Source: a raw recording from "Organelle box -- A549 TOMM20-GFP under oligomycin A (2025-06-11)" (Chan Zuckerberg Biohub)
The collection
Live, uninfected A549 human lung adenocarcinoma cells, endogenously GFP-tagged at TOMM20 (mitochondrial outer membrane), were given oligomycin A (0.5 or 5 µM), which blocks mitochondrial ATP synthase, or DMSO vehicle, 3 h or 21 h before the first frame. Each condition has 9 fields from one well; fields may overlap and are not independent replicates.

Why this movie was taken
It is one vehicle-control field (well 04, DMSO given 3 h before the first frame), for comparison with oligomycin-treated wells. It was not chosen for what it shows and may be uneventful. Top left: TOMM20-GFP. Top right: brightfield, one plane. Bottom left: nuclear stain (DAPI channel). Bottom right: merge, GFP green, nuclear stain magenta. Only 3 frames, at 3, 4 and 5 h after treatment; cells can move, divide or detach unseen between them. Spinning-disk confocal, 0.349 µm per pixel. GFP is a maximum projection that may not span the cells' whole depth. Fluorescence is reduced in size, with fixed contrast and gamma 0.7; the brightest parts can saturate. Bleaching, drift and focus are uncorrected.

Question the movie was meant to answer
In vehicle-treated cells, what do the mitochondria, nuclei and cell shape look like, and do they change between 3 and 5 h after treatment?

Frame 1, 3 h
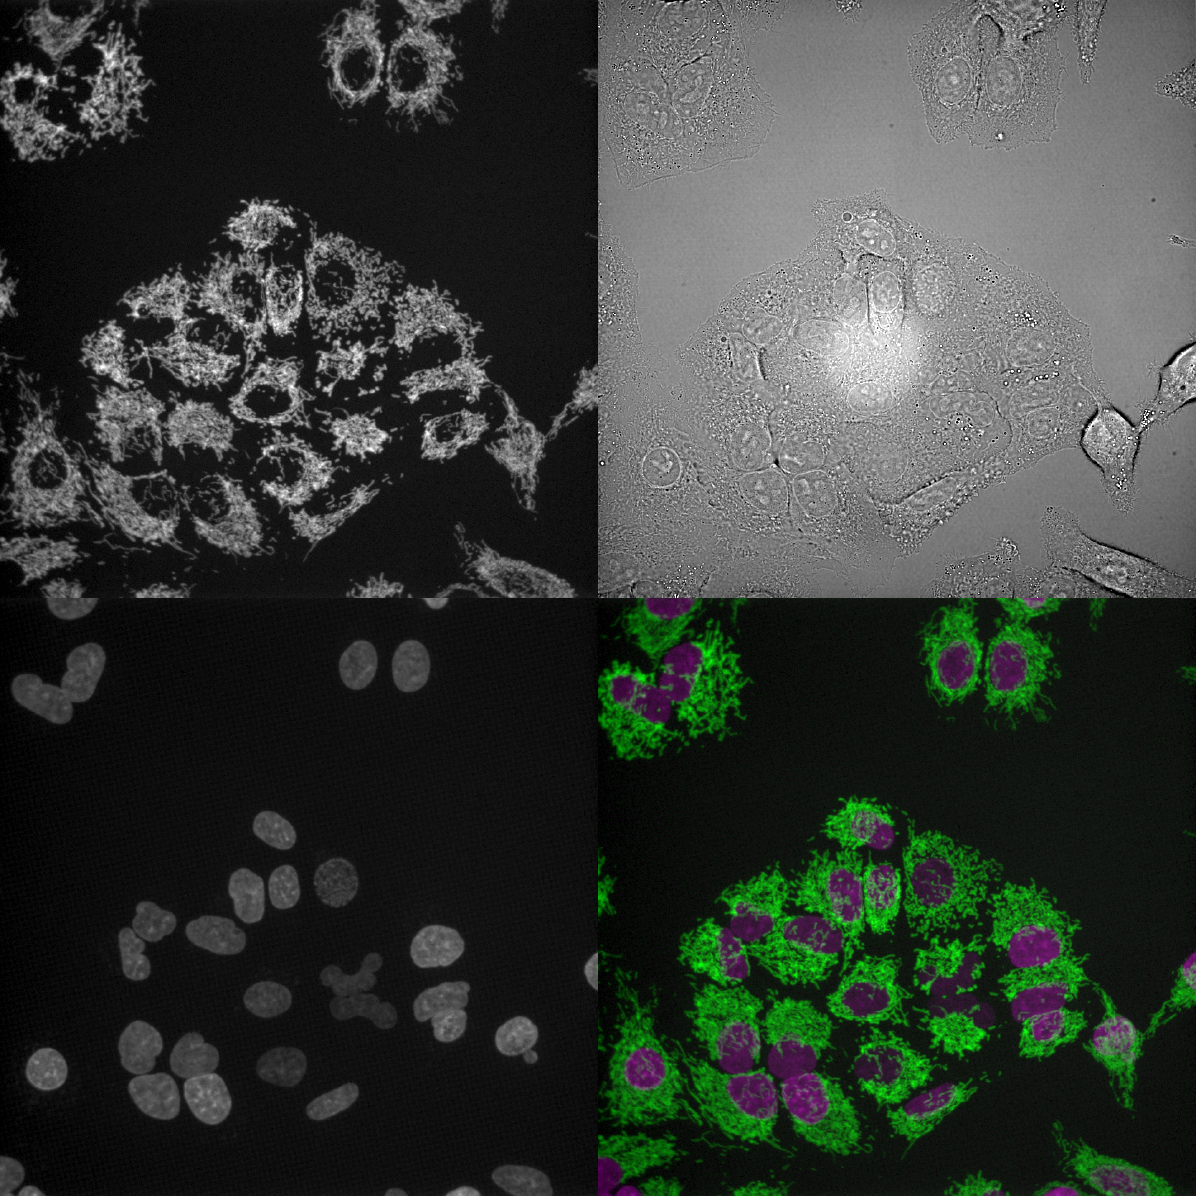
These are A549 lung epithelial cells, growing as a spread island with cells packed edge to edge and a few neighbours outside it. TOMM20 is an import receptor on the mitochondrial outer membrane, so the GFP outlines the organelles but does not report their membrane potential or ATP output. Normally, respiration pumps protons across the inner membrane and ATP synthase uses their return to make ATP, while fusion, fission and transport along microtubules shape the network. Oligomycin blocks the synthase and, in other work, can drive fragmentation; this DMSO field shows the unblocked baseline.

At 3 h most cells hold dense, mostly tubular mitochondria around the nucleus, with finer tubules reaching into the flat margins. The network varies: one broad cell on the island's upper edge has shorter, more separated pieces, so some fragmentation occurs without the drug. That cell's chromatin is granular, possibly from early condensation before mitosis. Two dim, lobed nuclei lie against each other in the island, but a cell border runs between them and each has its own mass of mitochondria on the outer side, so they belong to two neighbouring cells, perhaps sisters. Several other nuclei are indented, and one outside the island has a small adjacent body, probably a bleb or micronucleus. Most cells are flat and attached, with little sign of widespread toxicity.

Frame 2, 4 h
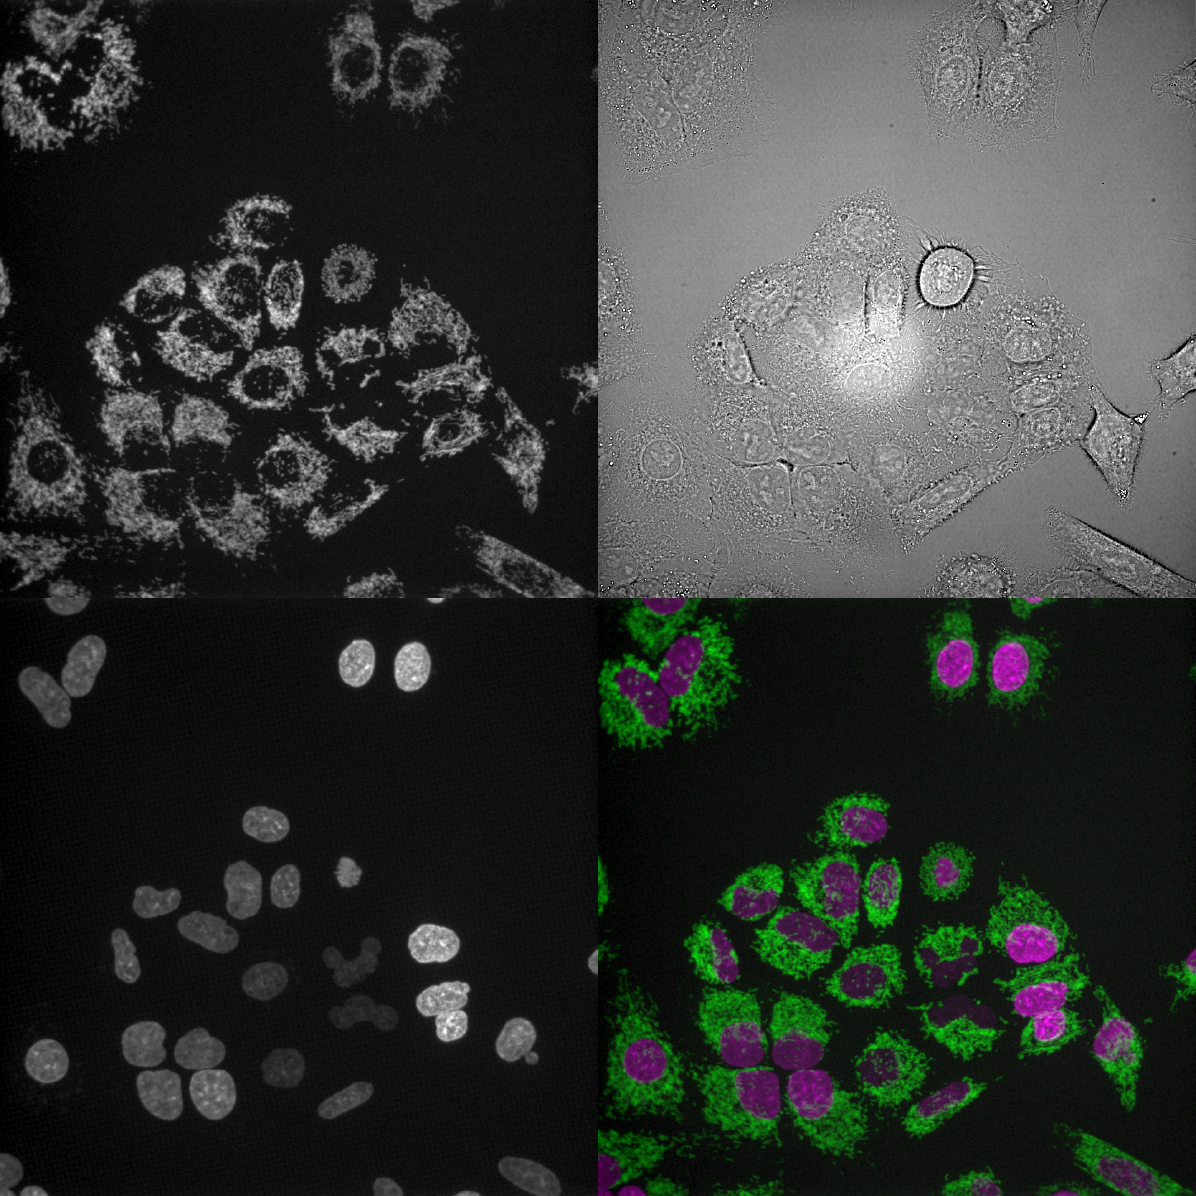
The cell at the island's upper edge has entered mitosis, supporting the earlier reading of its granular chromatin as early condensation. It has rounded up, leaving thin retraction fibres attached to the substrate, and its chromatin is one compact mass about 10 by 8 µm with short arms at its edge, so it is most likely in prometaphase; no separated sister sets are visible. Its total DNA stain is nearly unchanged, so the brighter chromatin reflects packing. Short mitochondria surround the chromosomes. In other cells, CDK1 activates the fission protein DRP1 at mitotic entry, helping share the organelles between daughters (PMC7998912), so this cell's short mitochondria at 3 h were probably cell-cycle related rather than damage.

Elsewhere, the cells stay attached and keep perinuclear networks, but the mitochondria now form shorter connected stretches, by roughly a fifth across the field, and peripheral tubules are sparser. The organelles stay about as sharp as before, so a focal shift is an unlikely cause. Three nuclei along the island's right side hold 2 to 2.5 times more concentrated stain, and the pair above the island about 3.5 times, with only slight shrinkage, probably from changed dye uptake or efflux. The pair's TOMM20 signal has fallen to under half, against roughly 70% elsewhere, so these two cells are changing first. The two lobed nuclei remain dim and undivided, and have moved apart from about 12 to 18 µm between centres.

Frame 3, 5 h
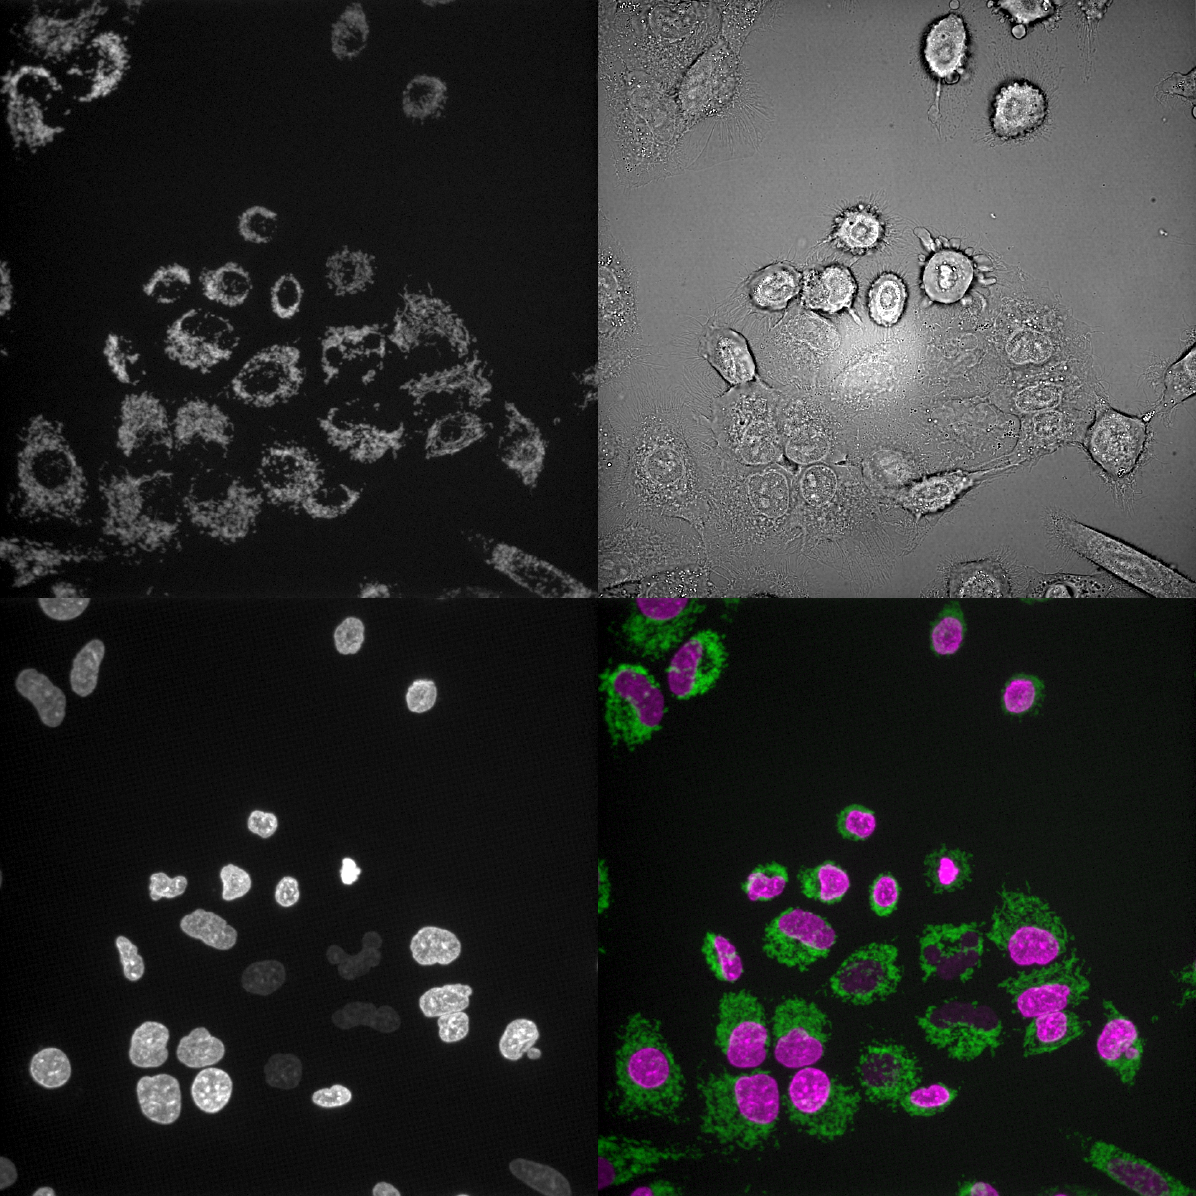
Cells at the island's upper edge, the pair above it and an elongated cell at the lower edge have pulled in their flat margins and contracted, most rounding up, some with blebs or thin tethers. Their mitochondria are crowded around brighter nuclei whose outlines are a quarter to a half smaller, partly because rounded cells have taller nuclei. These nuclei keep interphase outlines rather than forming chromosomes, so this is stress contraction, possibly early apoptosis, and not a wave of mitosis. Actomyosin pulling on weakened adhesions probably drives it.

DNA stain has also risen two- to nearly fivefold in an hour in most nuclei that were not already bright, including flat cells whose nuclei shrink little, so dye is entering or being retained across the island. Bright stain alone therefore does not predict collapse, although the dimmest nuclei all lie in flat cells.

The mitotic cell has no separated chromatids an hour on, and swollen protrusions have grown on its surface. Its chromatin is somewhat smaller and holds at least twice the dye, a gain it shares with interphase neighbours, so brightness alone does not show abnormal compaction. Delay or death in mitosis is possible; in RPE1 cells, chromosome separation follows nuclear envelope breakdown by about 20 min and bright light lengthens this (PMC10620154).

Most interior and right-side cells stay flat with perinuclear networks, but even there TOMM20 signal is about half its 3 h level, to which bleaching may contribute. Without oligomycin, light and DNA-dye damage, DMSO or culture conditions could be responsible.

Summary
In these A549 cells, mitochondria fuse, divide and move along microtubules, while actin and adhesions keep the cells flat. TOMM20-GFP shows the shape of the outer membrane, not ATP production. At 3 h, the cells form a spread island, with dense, mostly tubular mitochondria around their nuclei. One cell at the upper edge has granular chromatin and short mitochondria. By 4 h it has rounded up with compact chromosomes, most likely in prometaphase. The other cells stay flat, but their mitochondria form shorter stretches with sparser peripheral tubules, and five nuclei stain 2 to 3.5 times more brightly. By 5 h, several cells along the island's upper edge, the pair above it and an elongated lower cell have contracted, some with blebs or tethers. Their nuclei are smaller but keep interphase outlines, suggesting stress or early apoptosis. DNA stain has risen in most nuclei, including those of cells that stay flat. The mitotic cell shows no separated chromatids, suggesting mitotic delay or death. Most other cells remain spread.

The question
The movie answers this partly. At 3 h, vehicle-treated cells are mostly flat, with tubular perinuclear mitochondria and oval, indented or lobed nuclei. They do change: mitochondria shorten at 4 h, and at 5 h a subset of cells has contracted with smaller, bright nuclei (compare 4 and 5 h). Focus drift or bleaching does not readily explain the 4 h shortening, because the organelles stay sharp and dimming alone would not shorten them. TOMM20 signal falls to about half by 5 h, with bleaching a possible part. Two other fields of this vehicle well also contract at 5 h (one overlaps this field), whereas a field given DMSO 21 h earlier stays flat, dims by only a quarter and gains little stain. Vehicle as such is therefore an unlikely sole cause, although one field per well cannot separate time since DMSO from handling, dye or light. Cells in a 5 µM oligomycin field also contract at 5 h, but only a few do in a 0.5 µM field. This well does not provide a stable baseline, and contraction in oligomycin wells cannot be credited to the drug alone.

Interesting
1. The four dimmest interphase nuclei, two of them lobed and in neighbouring cells, stay dim and belong to cells that remain flat. Lower dye uptake or stronger efflux (ABCG2 exports Hoechst dyes in other work, PMC5381900) may protect them; alternatively, stress may cause the dye gain. Of five nuclei already bright at 4 h, two belong to cells that contract and three to cells that stay flat, and cells in the 5 µM oligomycin field contract without an overall dye gain, so dye gain is neither sufficient nor always required. Confidence is low. Test by omitting dye, varying light dose and inhibiting ABCG2.

2. Mitochondria shorten by 4 h, before most contraction at 5 h. Flat cells show it too, and some shortening occurs in all comparison fields, with or without oligomycin and least in the 21 h DMSO field, so it may reflect conditions shared by the wells and need not predict collapse. Confidence is moderate that it is real and low for cause. Test with z-stacks every few minutes and a membrane-potential dye.

3. The mitotic cell seems delayed: it was already condensed at 4 h and is unseparated at 5 h. Its brighter chromatin partly reflects the dye gain shared with neighbours. A mitotic cell in the 0.5 µM oligomycin field also fails to separate its chromosomes over three frames, and bright light prolongs mitosis in RPE1 cells (PMC10620154). DNA damage or spindle failure could also explain it. Confidence is moderate for delay and low for cause. Test with frequent imaging, a tubulin marker, and γH2AX and cleaved caspase-3 staining.

